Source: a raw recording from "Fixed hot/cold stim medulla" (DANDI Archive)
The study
Live larval zebrafish are imaged by two-photon microscopy while the water flowing past them is warmed and cooled. Hindbrain planes are recorded one after another, each during its own run of the same roughly 18 min temperature sequence, to ask how medulla neurons represent hot and cold.

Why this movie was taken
It is one recording of many, not chosen for what it shows, and may be uneventful. Fish 71, 6 days post fertilisation, nac -/-; Elavl3-H2B:GCaMP6s; plane index 14, aimed at the medulla, though neighbouring regions may be in the field. The indicator is in neuronal nuclei: each small spot is a nucleus, brighter when its neuron is active. One grey panel, one optical plane, 0.893 µm per pixel; orientation may be rotated or mirrored. 171 frames, 0-1068 s, each a 6.3 s average of 15 raw frames, so faster changes are blurred. Smoothed, fixed contrast, gamma 0.75; no motion or bleaching correction; focus can drift and fine speckle is noise. Approximate temperatures: 24.6 °C to 50 s; 20.9 at 86 s; about 23.8 at 114-148 s; about 28 at 178-213 s; about 30.4 at 231-339 s; 21.0 at 430 s; 19.6 at 512 s; 23.4 at 554 s; 24.9 at 638 s; 28.9 at 667 s; about 30 at 742-763 s; 26.1 at 824 s; 24.6 at 882 s; 21.2 at 927 s; about 19.8 at 981-992 s; 26.2 at 1030 s; about 25.3 at the end.

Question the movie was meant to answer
Does the fluorescence of nuclei in this plane change with water temperature or its direction of change, and if so, where and when?

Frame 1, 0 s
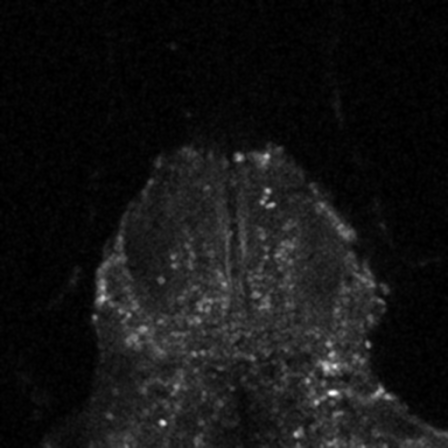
The hindbrain of this larva turns skin temperature into swimming commands. From other larval zebrafish work, trigeminal sensory neurons detect heating and cooling and send axons into the medulla. Neurons there recode that input, some following the temperature level and others the direction of change, before premotor circuits adjust swimming. Here each neuron reports through calcium: firing opens calcium channels, calcium reaches the nucleus, and H2B-anchored GCaMP6s brightens. Nuclear signals rise and decay over seconds, so they should follow this slow stimulus but not individual spikes.

The medulla shows two roughly mirror-image halves separated by a narrow midline cleft, probably ventricle or midline tissue. It tapers toward the spinal cord at its caudal end and widens rostrally, where a transverse line of nuclei marks a boundary with another region. Neuronal nuclei form loose columns beside the cleft, while the dim, nucleus-poor lateral zones are probably neuropil, where axons and dendrites meet.

The water is at about 24.6 °C, before the first cooling, so this is the baseline. Most nuclei are dim, but a few are bright, notably a small caudal cluster to one side of the midline and a group at the lateral edge of the transverse boundary on the same side. One frame cannot separate ongoing firing from high indicator expression or autofluorescence; changes through the coming cooling and warming must decide.

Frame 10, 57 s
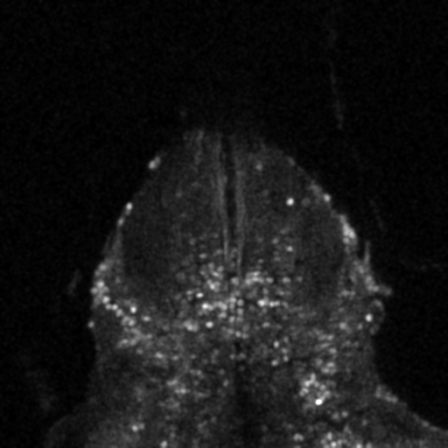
The neurons have spent most of this interval at steady temperature, and only the last few seconds reach the start of cooling. The tissue moved through the focal plane between 0 and 13 s: many nuclei were replaced at once, and transverse rows flanking the midline came into view. The bright cluster I noted at 0 s therefore left the plane rather than fell silent, and the usable baseline begins at 13 s.

From then on the same rows persist, but the midline nuclei and an isolated nucleus farther caudally on one side brighten and dim together. They peak at 31, 44 and 57 s, with dimmer averages between, and the isolated nucleus roughly doubles each time. Two of these three peaks fall at a constant 24.6 °C, so the one at 57 s is not evidence of an early cooling response. Shared peaks in separated cells fit brief network bursts, perhaps linked to attempted swimming, though small depth jitter could add to them. A thermal response would have to outlast or outgrow this background flicker as the water falls toward 21 °C.

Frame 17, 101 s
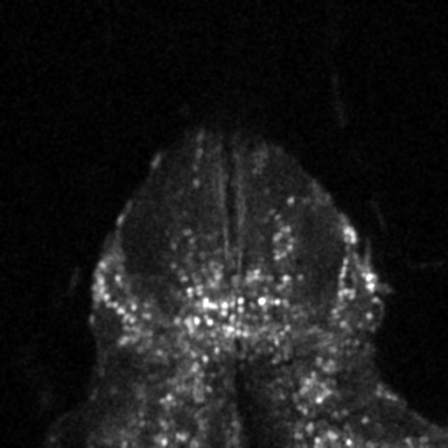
The neurons show no sustained, plane-wide brightening as the water cools to about 21 °C. The midline rows and the isolated caudal nucleus keep flickering together: they dim by 69 s, reach their highest peak so far at 75 s near 22 °C, and are dim again by 82 to 88 s, near the coldest point. The 75 s peak is only slightly above those seen at constant temperature and lasts one average, so spontaneous bursts explain it as well as cooling does.

At 101 s, about 15 s into rewarming, the midline nuclei double in brightness within one average, and the nuclei rostral to them, a ring of paramedian nuclei and a chain along the lateral neuropil edge brighten too. The whole medulla is also sliding toward the spinal cord, by about 3 µm since 88 s. The cleft walls barely change and many midline nuclei keep their places, so much of the rise is probably real firing, either a swim-related burst or a response to the onset of warming. Some of the newly seen cells may instead have been carried into focus.

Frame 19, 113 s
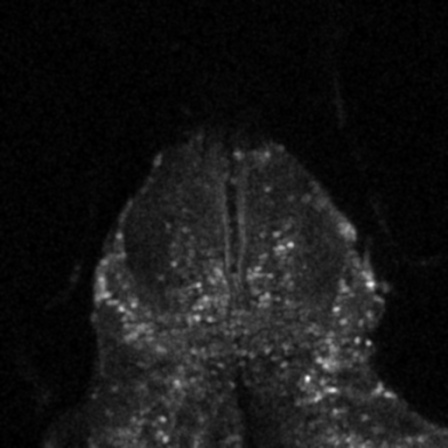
The larva's medulla is displaced toward its spinal cord as this rewarming step proceeds, so the neurons' responses can be followed only to 107 s. It has slid about 5 µm since 88 s, smoothly over several averages and in step with the warming water. That looks more like thermal or mechanical displacement than an abrupt swim.

Between 101 and 107 s the same midline row, paramedian ring and lateral chain stay in place, while many midline nuclei dim. Because the ring and lateral chain change less, part of the midline brightness at 101 s was probably a calcium transient now decaying as calcium is pumped out, although a slight depth drift could also contribute. That decline while the water is still warming toward 23.8 °C argues against these cells simply tracking temperature; a brief response to warming onset or swim-related firing both remain possible.

By 113 s the row and ring are gone, the caudal outline begins to flatten, and some nuclei are drawn into short transverse streaks. The focal plane therefore changed during this average, and the missing row left the plane rather than fell silent.

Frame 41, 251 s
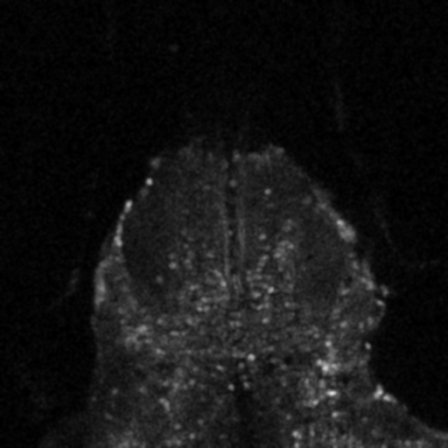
Most medulla neurons show no plane-wide activation as the water warms in two steps, from 23.8 °C to about 28 °C and then 30.4 °C. The paired groups flanking the midline are dim from 157 to 251 s, but this follows depth: the tissue alternates between a plane with a flattened caudal outline at 119-132 and 157-251 s, and a rounded one at about 144 s. The groups look bright only at or near the rounded plane, and were just as dim in the flattened plane at 119-126 s, in 23.8 °C water. Their dimming is therefore not evidence that warmth silences them. At 132 s, still at steady temperature, a paramedian group and a midline cluster brighten together for one average, probably a spontaneous burst.

Three nuclei on one side of the midline behave differently. Two close together and a third farther rostral begin to brighten at 201-207 s, near 28 °C, peak at 220 s as the second warming step starts, and stay intermittently bright through 251 s, while surrounding nuclei and the plane change little. These are candidates for neurons excited by warmth; a spontaneous burst is possible, and persistence in hot water would help separate the two.

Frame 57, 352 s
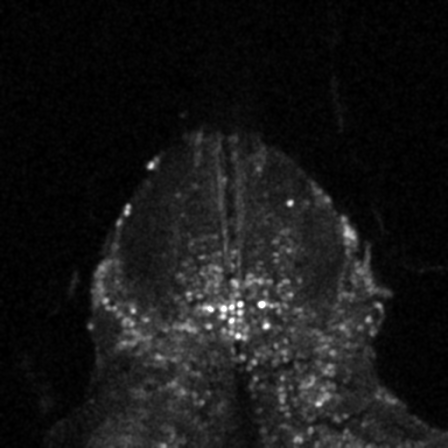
The medulla holds a stable hot period with one strongly active paramedian neuron, then a midline group becomes active just after cooling starts. The tissue shifts between 258 and 264 s, but from 270 to 333 s, near 30.4 °C, the same rows persist with little change beyond individual flicker. The bright paramedian nucleus is the rostral member of the trio that lit up during warming at 201-220 s. It is bright by 258 s, before the shift, and then stays about five times above its level at 157-195 s, so high expression alone does not explain it. Tonic heat-related firing is likely, though depth differs from the earlier warming.

From 339 s a compact midline cluster and the isolated caudal nucleus rise together, slowly at first and then sharply at 352 s, when both are two to three times brighter than at 333 s. The water has only reached about 29 °C. The nuclei were already faintly visible in the same places and the cleft walls do not change, so this is brightening in place rather than new cells entering the plane. It fits a response to falling temperature rather than to cold itself, but the same cells also flickered together at 31 and 44 s without any cooling. Decay or persistence as cooling continues will help.

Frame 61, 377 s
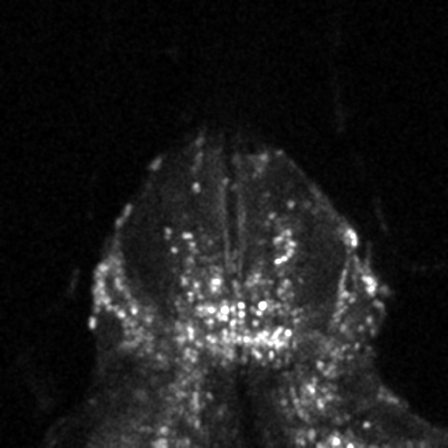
The medulla neurons keep a maintained midline signal through the first part of this cooling, then a much wider set brightens within one 6 s average. The compact midline cluster rises slightly from 352 to 371 s. A single swim-related transient should have begun to decay by then, and these nuclei were dim in the same places at 333 s, so sustained firing fits better than high indicator expression. The isolated caudal nucleus brightens further to 364 s. The heat-linked paramedian nucleus is still fully bright at 371 s, with the water near 27 °C.

By 377 s a dense transverse band of nuclei just rostral to the cluster is bright, more strongly on one side, along with the paramedian ring farther caudal and the lateral neuropil edge. The ring and chain resemble those at 101 s, during warming, which argues against a purely cooling-specific response. The band was already building at 371 s, the cleft walls hold, and many midline cells stay in place, so most of the brightening is probably real, synchronous firing, perhaps during an attempted swim. The tissue does slip slightly sideways, and the isolated caudal nucleus and the heat-linked nucleus dim, so a small depth change also contributes.

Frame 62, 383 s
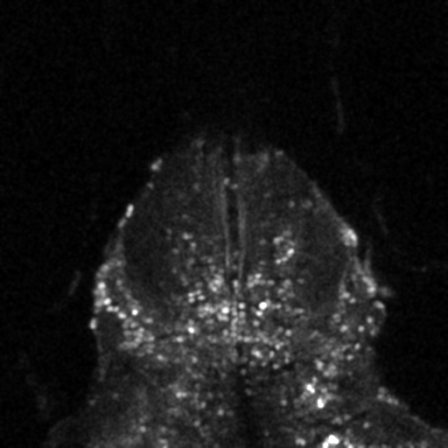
The dense band of neurons rostral to the midline cluster loses most of its brightness within one average, although the water is still cooling through probably the mid-20s °C. A signal tracking falling temperature should have persisted, so a sustained cooling response is unlikely for this band; a brief burst, perhaps with an attempted swim, fits better. The ring and part of the transverse row stay in place and simply dim, as decaying calcium would look. The speed does not rule this out: a single nucleus here lost about two thirds of its signal in one average at 75-82 s.

The midline cluster dims as well, though less completely. The heat-linked paramedian nucleus, bright from 258 to 371 s, has fallen to background now that the water is near 26 °C, which fits a cell driven by warmth. The tissue has also slipped about 1 µm sideways since 371 s, and the isolated caudal nucleus and one lateral chain fade, so a slight depth change may add to these losses. Another paramedian nucleus, part of the cluster's row, stays bright throughout.

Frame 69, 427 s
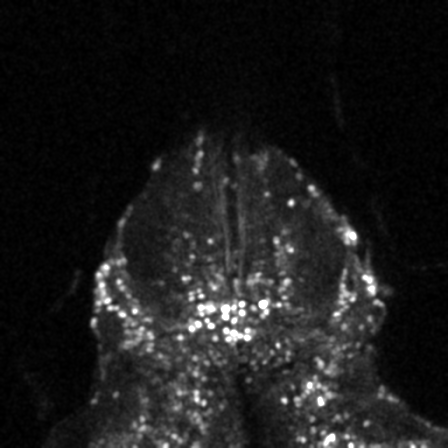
The midline neurons show the clearest temperature-linked candidate so far: a selective, sustained rise as the water cools to about 21 °C. The tissue settles between 383 and 390 s, when the ring fades and the compact cluster sharpens. By 396 s its nuclei have regained their 371 s level, and they then keep their positions and brighten together, mostly by about 415 s, to roughly five times their level in hot water. They remain high through 427 s. The lateral chain on one side, a short caudal row and the isolated caudal nucleus also brighten, the last with its usual flicker.

Small nuclei just rostral to the boundary stay dim and the cleft walls barely change, so depth drift alone is a poor explanation, though slow drift could contribute. This gradual, maintained rise suggests sustained firing, probably driven by input from cooling or cold, more than a single swim burst. Because the cluster had already switched on at 352 s in still-warm water, cold level alone cannot be the trigger.

Neurons following cold level should stay bright near 19.6 °C, whereas those following cooling rate should fade as cooling slows. The lack of a similar rise near 21 °C earlier is a caution; the cooling then was as fast but much briefer.

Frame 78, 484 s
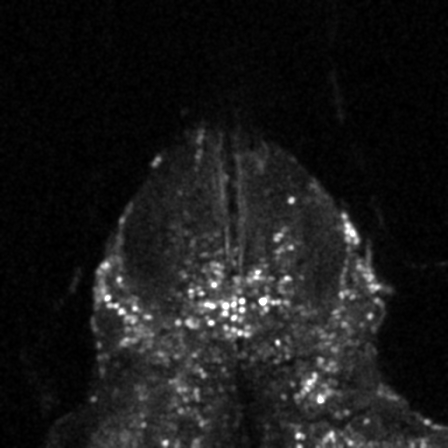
The midline neurons lose part of their cold-period signal while the water keeps getting slightly colder, which does not fit simple coding of cold level. Cooling has slowed about sixfold, from roughly 0.1 to under 0.02 °C per second. The compact cluster dims by about a quarter from 427 to 484 s, with most nuclei holding their positions and its flanking and rostral members fading most. The decline is uneven, with a partial recovery around 465 s. Firing that follows cooling rate, or an adapting response to cold, would both look like this; the decline is too slow to be just calcium clearing after one burst.

Slow depth drift is a serious alternative, because the lateral chains and edge nuclei fade too and some rostral nuclei blur or change shape. Even so, the loss is not uniform: the bright nucleus in the cluster's row and the isolated caudal nucleus persist, the latter brightening again at 459-471 s, and a few small nuclei just caudal to the cluster hold steady or brighten slightly. Because the cluster is still well above its hot-water level, a smaller cold-level component remains likely. Rewarming after 512 s should test it.

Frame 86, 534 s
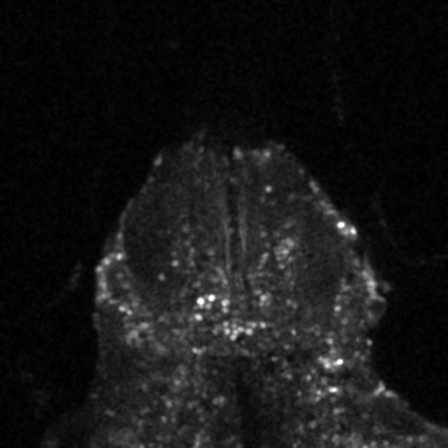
The midline neurons stop declining near the coldest point, but tissue movement then spoils the rewarming test. From 484 to 503 s, at about 19.8 °C, the cluster holds or recovers slightly. This plateau weakens my suggestion that its signal simply follows cooling rate, and leaves room for a maintained cold-level component.

At 509 s, still near the minimum, the cluster loses about a third of its brightness within one average. The cleft walls and most nuclei keep their positions and the isolated caudal nucleus and lateral edges dim too, so a shared fall in activity is at least as likely as a depth change. By 528 s, with rewarming under way, several cluster and flanking nuclei are brighter again. Neither cold-level nor cooling-rate coding predicts that rise; the medulla is by now sliding toward the spinal cord, as it did in the first rewarming, so the plane is changing, and a burst is also possible.

At 534 s the plane flips to the one with the flattened caudal outline. The row of the compact cluster vanishes, too abruptly for calcium decay, while a ring of nuclei, a bright paramedian group on one side and a small midline cluster rostral to it appear. The loss of the row is therefore not evidence of silencing by warming. The smooth slide before the flip suggests mechanical displacement by warming more than an attempted swim.

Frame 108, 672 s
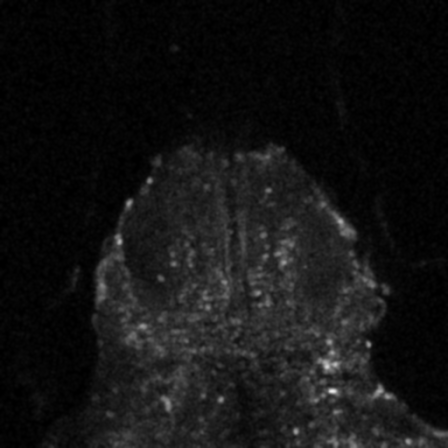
The neurons first seem to silence with warming and then contradict it. The paramedian group on one side and the compact midline cluster rostral to it stay bright from 534 to 565 s, as the water warms to about 23.6 °C, are half gone at 572 s and are dim by 578 s, when warming has nearly stopped. At 591 to 597 s, in the same plane and with the water slightly warmer at about 24.1 °C, both groups brighten again to roughly two thirds of their earlier level. They rise and fall together without a matching temperature change, as they also did at 132 s near 23.8 °C. Episodic bursting, perhaps more likely in cool water, fits better than a signal that tracks temperature. The medulla slips about 1 µm at 572 s, but the return of the same nuclei shows that they had not left the plane.

The tissue shifts to the rounded plane by 603 s, so brightness near the cleft at 603 to 628 s cannot be compared. It flips back by 647 s, soon after warming resumes. By 672 s, near 29 °C, the ring and isolated caudal nuclei are back, yet the two groups remain dim despite the recent fast warming. That argues against simple warming-rate coding and allows that warmth suppresses their bursts.

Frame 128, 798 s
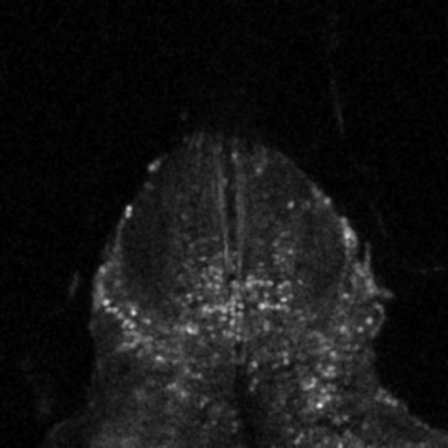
The trio of paramedian neurons that lit up in the first heating lights up again in hot water, the best sign so far of a heat-linked response. The same three nuclei on one side of the midline are mostly dim at 678 to 710 s, as the water creeps from 29 to 29.8 °C, and brighten by 716 to 735 s near 30 °C while many neighbours hold steady. The rostral one then stays mostly bright, with gaps, through 779 s and weakens by 785 to 798 s as the water cools below 29 °C. It did much the same between 201 and 377 s. Recurrence in the same cells at similar temperature makes chance bursting less likely. Depth is a confound, because the plane shifts between 722 and 741 s, but these cells brighten before it moves far.

Midline neurons change much less as cooling begins at 763 s. Their transverse rows are visible from 754 s and stay dim through 792 s. By 798 s, at about 28 °C, the rostral row, the midline column and the lateral chain on one side rise modestly. This is half the level reached at 352 s, at a similar stage of faster cooling, so it gives only weak support for a response to falling temperature. A swim-related burst is also possible.

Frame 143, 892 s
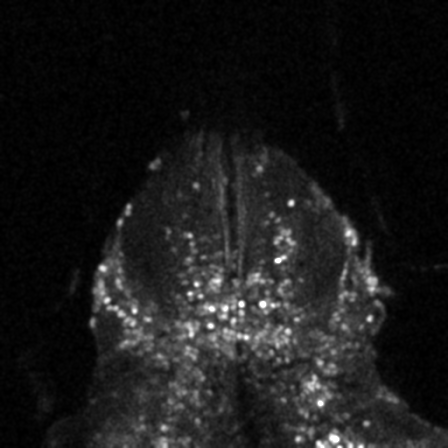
Midline neurons flicker in shared bursts through the slow cooling, then many neurons brighten together at 892 s, at roughly 24 °C. The midline rows and the isolated caudal nucleus peak together at 823, 836-842, 867 and 879-886 s, dimming between, much as they did at a constant 24.6 °C early in the recording. These brief bursts do not follow the smooth fall in temperature, so they weaken the support I gave a cooling response at 798 s. The heat-linked paramedian nucleus joins the bursts until 848 s and is dim by 854 s, near 25 °C.

At 892 s, just after cooling speeds up from about 0.03 to 0.08 °C per second, the midline rows, a dense band rostral to them, the paramedian ring and the lateral edge nuclei all rise. The cleft walls and caudal outline hold their shape and many nuclei keep their places, so this is probably real synchronous firing, driven by faster cooling or an attempted swim, more than a change of depth. The same ring and band appeared at 377 s during cooling, and the ring at 101 s during warming, which weakens a purely cooling-specific reading.

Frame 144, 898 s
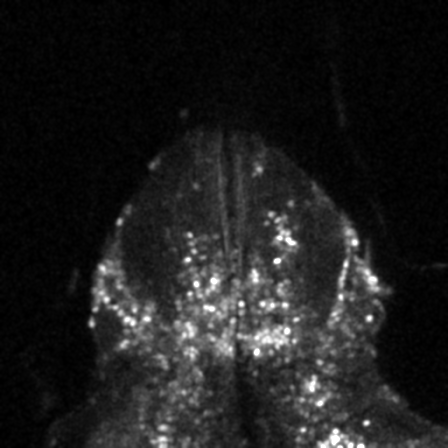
The rostral band of neurons brightens further, more on one side, as fast cooling continues to roughly 23 °C. The lateral neuropil edge on that side becomes a continuous bright chain and the paramedian ring fills in with bright nuclei, while several midline-row nuclei and the isolated caudal nucleus dim. The burst is therefore spreading or changing its members rather than rising everywhere, which fits a sequence of recruited cells better than a shared cold-driven response.

Tissue movement adds uncertainty. The caudal outline hardly changes, but the cleft walls soften, so the brain probably moved slightly during this average and blurred nuclei together. An attempted swim could both move the brain and recruit these cells, although nothing here records the tail. The one-sided band and lateral edge closely resemble 377 s, also during fast cooling, when the band largely faded within one average. Several nuclei near the boundary hold their positions, so much of the rise is probably a real calcium signal.

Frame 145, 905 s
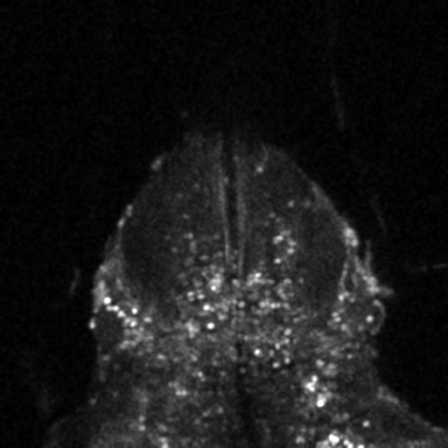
The rostral band of neurons loses most of its brightness within one average, although the water is still cooling fast through roughly 23 °C. A response to cooling rate or to cold level should have held or grown, so neither explains this band. It repeats 377 to 383 s, when the same one-sided band appeared and collapsed during the earlier cooling.

Where the band was a dense bright mass, separate small nuclei now show, the cleft walls sharpen, and the lateral neuropil edge breaks from a continuous chain into scattered nuclei. The tissue has therefore settled after a movement, and some of the loss is refocusing. Yet a bright nucleus just rostral to the band, the rostral lateral group and part of the midline row keep their positions, and several nuclei of the paramedian ring stay in place but dim. Calcium decaying after a brief burst, perhaps with an attempted swim that also moved the brain, can explain much of this, because single nuclei in this fish repeatedly lost more than half of their signal in one average while the plane was steady.

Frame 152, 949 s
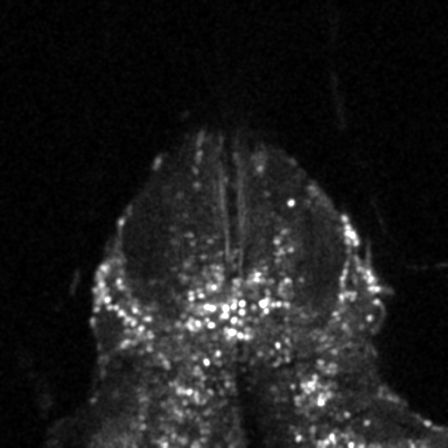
Midline neurons switch into a strong, maintained active state as the water falls to about 21 °C, repeating the candidate cold response from the first long cooling. After the burst at 892-898 s they fall back to their resting level by 911 s, although the water is still cooling fast. They then brighten in place from 923 s, have doubled by 930 s, and keep rising through 949 s to almost three times their 917 s level. The isolated caudal nucleus joins them, as do a short caudal row beside the cleft and lateral edge nuclei; similar partners appeared at 427 s.

Cooling slows about threefold after 927 s without a matching decline, so firing tied to cold level, or slow integration of cooling, fits better than simple cooling-rate coding. A single swim burst should be fading by now. But a fixed cold threshold does not fit both cycles: the same cluster switched on near 29 °C at 352 s and here only near 22 °C.

The cleft walls, a rostral lateral group and many dim midline nuclei keep their positions, so depth shift is a poor explanation here. The lack of a comparable rise near 21 °C at 86 s remains a caution.

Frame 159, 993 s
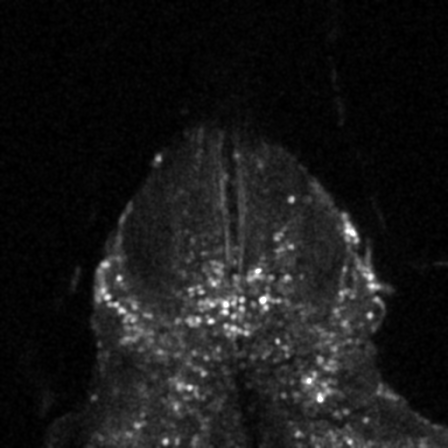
The midline neurons keep their active state as the water reaches its coldest point, about 19.8 °C. The compact cluster and its flanking nuclei hold their positions and stay within about a fifth of their 949 s level through 986 s, dipping at 961 s and recovering at 974 s, although cooling is slowing to almost nothing. Because these nuclei were dim at 917 s, high indicator expression alone cannot explain the plateau. Sustained firing driven by cold level fits best, and a pure cooling-rate response fits poorly. Even so, the cluster faded over a similar part of the first long cooling, so adaptation or drift may differ between the two cycles.

Their partners do not all persist: two bright nuclei rostral to the cluster fade by 967 s, and the lateral chains thin out, through falling activity or drift.

At 993 s, as rewarming is just beginning, the cluster dims, but so do the isolated caudal nucleus, the lateral edges and the rostral groups, and the medulla slides about 1 µm toward the spinal cord. This broad loss probably reflects a shift in depth more than silencing by warmth.

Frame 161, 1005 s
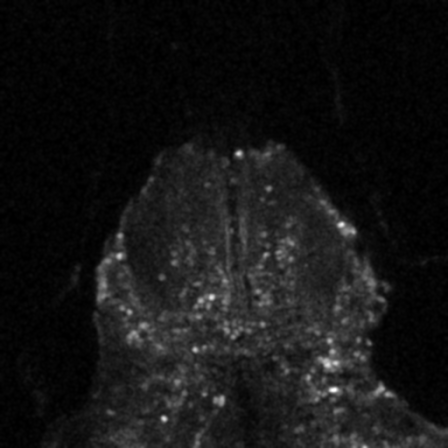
The larva's brain leaves the cold-period focal depth just as fast rewarming begins, so the midline neurons' response to warming is again largely hidden. By 999 s, at probably about 21 °C, the compact cluster dims with most nuclei still in place. Reduced firing as cold input falls would look like this, but the isolated caudal nucleus, the lateral chain and several rostral nuclei fade with it, and the medulla is sliding toward the spinal cord, so a depth shift remains the simpler explanation.

By 1005 s, at perhaps 22 °C, the caudal outline flattens, a ring of nuclei appears beside the midline, and smaller, differently arranged nuclei replace the cluster. Among them, the paramedian group on one side and the midline cluster rostral to it, last seen active at 597 s, are bright.

The same flattened plane appeared at 113, 157, 534 and 647 s, each time within about half a minute of fast warming starting. The smooth, repeatable slide before each flip suggests that temperature moves the tissue or focus mechanically, rather than that warming triggers swims. The apparent cold response could be partly inflated by this, although the in-place brightening between 917 and 930 s still argues for real firing.

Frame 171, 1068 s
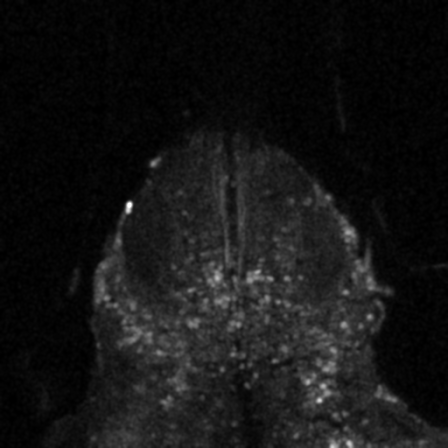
The paramedian group on one side and the small midline cluster rostral to it lose activity as the water warms. Both stay bright from 1005 to 1018 s, then dim at 1024 to 1030 s, at about 25-26 °C, while warming is still fast. That argues against warming-rate coding and fits fading cool-driven firing. The similar fall at 565-578 s, however, was followed by a return at 591-597 s, so the end of an episodic burst would look the same. The ring and lateral edge dim too, so drift contributes, but one paramedian nucleus and a bright rostral nucleus hold through 1024 s.

The tissue then changes depth between 1043 and 1055 s: the caudal outline rounds and rows flanking the rostral end of the cleft appear and persist to 1068 s. With the water near 25 °C, refocusing explains them better than a thermal response.

Overall, this plane shows no uniform temperature response. Selected midline neurons probably fire more during long cooling, most clearly at 390-503 and 917-986 s, and one paramedian neuron probably fires more in hot water. Shifting depth, spontaneous bursts in the same midline cells, their weak response near 86 s and their different onset temperatures keep this provisional.

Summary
Trigeminal neurons are known from other larval work to carry skin temperature into the medulla, where neurons recode it for swimming circuits. Here nuclear GCaMP6s reports each neuron's recent firing. Before and during the brief first cooling, midline neurons and an isolated caudal nucleus flickered in shared bursts, including at constant temperature. Three paramedian nuclei on one side lit up at 201-232 s as the water passed 28 °C and again at 716-735 s near 30 °C; the rostral one stayed bright from 258 to 371 s. A midline cluster switched on in place at 352 s, early in the first long cooling, rose to a maximum at 427 s, faded by about a quarter by 484 s and stayed well above its hot level to 528 s. In the second long cooling it rose between 917 and 930 s and stayed high to 986 s. A paramedian group and a second midline cluster fell at 565-578 s, returned at 591-597 s, and fell again at 1018-1030 s. Broader bursts, including a rostral band, appeared at 377 s and 892-898 s and collapsed within one average. The medulla slid along its axis and changed depth with each fast warming (113, 157, 534, 647 and 1005 s), replacing many nuclei.

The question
Partly. Fluorescence did not follow temperature across the plane. A selected midline group probably fires more during long cooling: it brightened in place from 339 to 427 s and from 917 to 949 s, to about three to five times its hot-water level, and held to about 19.8 °C in both cycles, with partial fading in the first. It is neither a simple cold thermometer nor a cooling-rate detector: it switched on near 29 °C in the first cycle and near 22 °C in the second, barely rose in the brief cooling to 21 °C at 86 s although that was equally fast, and outlasted fast cooling. One paramedian nucleus is a heat candidate: it brightened near 28-30 °C in both hot periods and had faded by about 26 °C at 383 s and 25 °C at 854 s, though with gaps and one early flicker at 24.6 °C. No convincing warming-rate response appeared. Falls at 565-578 s and 1018-1030 s look like bursts ending as much as silencing by warmth. Depth shifts hid most transitions to warming.

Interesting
1. The midline cluster switched on within 15 s of the first long cooling but only about 40 s into the last fast cooling, and hardly at all in the brief one. It may depend on how hot the water was before, on cooling duration, or on the network's spontaneous bursts. Confidence is moderate that it fires more in long cooling, low for the rule. Varied cooling durations and starting temperatures, imaged in a volume, would test this.

2. One paramedian nucleus was bright in both hot periods, with two neighbours joining briefly each time. It may be a heat-responsive medulla neuron. Confidence is low to moderate, because it is a single cell and the plane shifted near both onsets. Repeated hot steps with depth correction would test it.

3. A rostral band and lateral neuropil edge brightened, more on one side, at 377 and 892-898 s, both during fast cooling, and faded by 383 and 905 s while the caudal outline barely changed. This could be lateralised premotor firing during attempted turns. Confidence is low, as no swim was recorded. Tail tracking or motor-nerve recording would test it.

4. The medulla slid up to about 8 µm along its axis, toward the spinal cord on warming and back on cooling, following the rate of temperature change. The same happened in two other planes of this fish and in another larva, but not in two further larvae, so thermal or flow-driven displacement is likelier than struggling. A calcium-independent nuclear marker or bead reference, in paralysed fish, would separate movement from activity.

